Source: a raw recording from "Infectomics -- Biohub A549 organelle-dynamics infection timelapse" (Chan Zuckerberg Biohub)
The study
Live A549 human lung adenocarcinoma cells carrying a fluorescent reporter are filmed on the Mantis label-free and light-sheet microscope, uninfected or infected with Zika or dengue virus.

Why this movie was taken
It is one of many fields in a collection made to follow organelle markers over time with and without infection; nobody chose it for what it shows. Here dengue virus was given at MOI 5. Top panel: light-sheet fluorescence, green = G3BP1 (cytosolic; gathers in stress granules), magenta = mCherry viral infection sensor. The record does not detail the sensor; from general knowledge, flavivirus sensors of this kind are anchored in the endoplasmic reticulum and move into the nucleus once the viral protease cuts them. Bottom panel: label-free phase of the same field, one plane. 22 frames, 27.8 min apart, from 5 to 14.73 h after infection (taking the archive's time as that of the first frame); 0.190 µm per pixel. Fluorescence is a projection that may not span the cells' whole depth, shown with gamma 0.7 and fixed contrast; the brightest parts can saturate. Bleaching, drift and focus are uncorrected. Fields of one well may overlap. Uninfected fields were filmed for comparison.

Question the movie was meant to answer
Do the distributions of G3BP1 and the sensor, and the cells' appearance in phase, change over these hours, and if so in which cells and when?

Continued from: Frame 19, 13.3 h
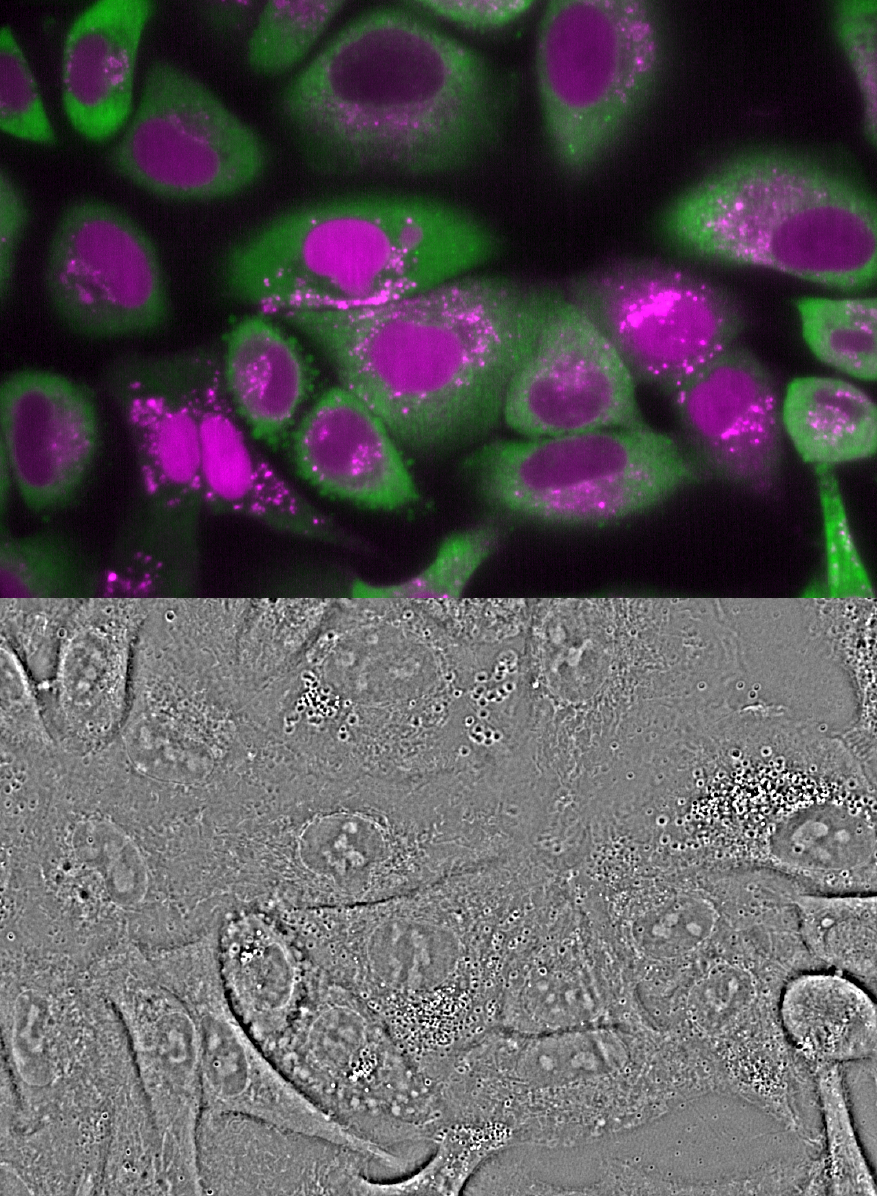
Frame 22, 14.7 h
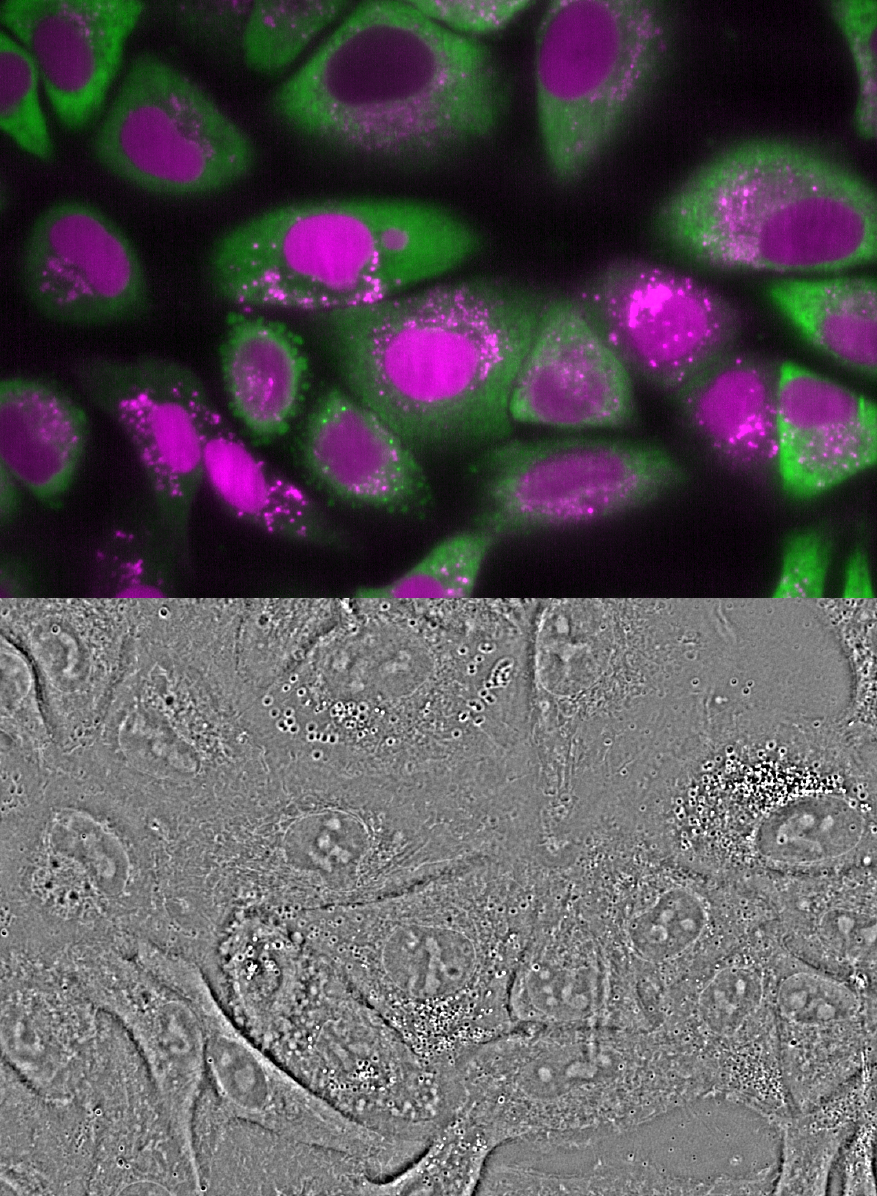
The lipid-rich cell's nucleus has kept accumulating sensor, matching the lens-shaped cell's by 14.7 h, and it did so without dividing. In phase its nucleus stays intact with distinct nucleoli, and its G3BP1 does not rise in parallel, which favours import of sensor cut by the viral protease. It is the extreme of a wider shift. By 14.7 h nine of ten measurable nuclei hold more sensor than the cytoplasm around them, against none at 5 h and none in two uninfected fields at the same time. Protease activity is therefore probably widespread, with the large top-centre cell a clear exception, although infection is not independently shown.

A new set of candidate stress granules has formed. The lower daughter of the spindle-shaped cell had diffuse G3BP1 at 13.8 h; at 14.3 and 14.7 h about twenty sharp dots surround its nucleus, separate from its sensor puncta and inside its blebbed margin. Its nuclear sensor is about twice its mother's. Its sister and the most strongly sensor-filled cells keep diffuse G3BP1, so granules come and go without tracking sensor level.

The G3BP1-rich daughters at the right edge flattened by about 13.8–14.3 h and their nuclei enlarged, holding about half the lens-shaped cell's sensor. The later sensor-rich daughters, three hours past division, are dimmer than the earlier pair now but brighter than that pair was at the same age, so the gap between the pairs does not show that only the earlier one has cleaved sensor.

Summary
Dengue translates its genome at the ER, and its protease should free the sensor to enter nuclei. G3BP1 would condense if translation initiation stalled. At 5 h G3BP1 was diffuse, and sensor puncta, probably lysosomes or aggregates, surrounded dim nuclei. From about 7 h the undivided lens-shaped cell moved sensor into its nucleus: nuclear signal rose about fivefold by 14.7 h while its diffuse cytoplasmic sensor fell to about a sixth. Its lipid-rich neighbour rose slowly from about 10 h and steeply from 12.4 h, also without dividing. A sensor-rich pair born at 5.9 h developed strongly filled nuclei too, though expression and mitosis confound them. Most other nuclei roughly doubled or more by 14.7 h, while the large top-centre cell's stayed dark.

The culture kept cycling, with at least eight divisions between 5.5 and 13.3 h. Mitotic cells rounded, mixed nuclear and cytoplasmic contents, then excluded G3BP1 again from re-formed nuclei. Small G3BP1 granules formed in the upper-right cell and, more faintly, the lens-shaped cell at 11.9–12.9 h, and were gone by 13.8 h; a fresh set formed in one spindle-cell daughter at 14.3–14.7 h.

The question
Largely answered. The sensor shifts into nuclei, first and most convincingly in the lens-shaped cell and its lipid-rich neighbour, then in most cells after about 12 h. By 14.7 h nine of ten measurable nuclei exceed their surrounding cytoplasm, against none at 5 h; in two uninfected fields no measured nucleus does so at 14.7 h, while a second dengue field of the same well shows the same shift. Expression, division or focus alone therefore do not explain it. G3BP1 stays mostly diffuse but does redistribute briefly into granules in three cells. In phase, the large changes follow division, and the sensor-filled, undivided cells keep ordinary nuclei and nucleoli. No viral antigen stain proves infection cell by cell.

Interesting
1. Adjacent undivided cells doubled their nuclear sensor about four hours apart. This could reflect different viral dose, replication rate or sensor level. I am fairly sure of the delay, unsure of its cause. Test: protease-dead sensor, NS2B-NS3 inhibitor, and NS3 or dsRNA staining after filming; add neutralising antibody after inoculation to exclude late entry.

2. G3BP1 granules came and went. Similar dots appeared in sensor-filled cells of a second field of this well at 14.3–14.7 h and transiently in a dengue field of another well, and I saw no comparable burst in two uninfected fields around 11–13.3 h. This resembles the few sporadically oscillating stress granules reported in dengue-infected Huh7 cells (PMC5225315), against a general block on granule assembly. Moderate confidence that these are stress granules; the numbers are small. Test: eIF3B or TIA-1 co-staining, cycloheximide to dissolve them, PKR knockout, and filming every few minutes.

3. The small body beside the lens-shaped cell's nucleus excludes G3BP1, began more than twice as bright in sensor as the nucleus and stayed roughly constant, so the nucleus overtook it by about 9.6 h. That is not how a micronucleus importing cleaved sensor should behave; a vacuole, membrane inclusion or import-poor micronucleus would fit. Moderate confidence in the behaviour, low in the identity. Test: DNA, lamin and ER staining, and photobleaching recovery.

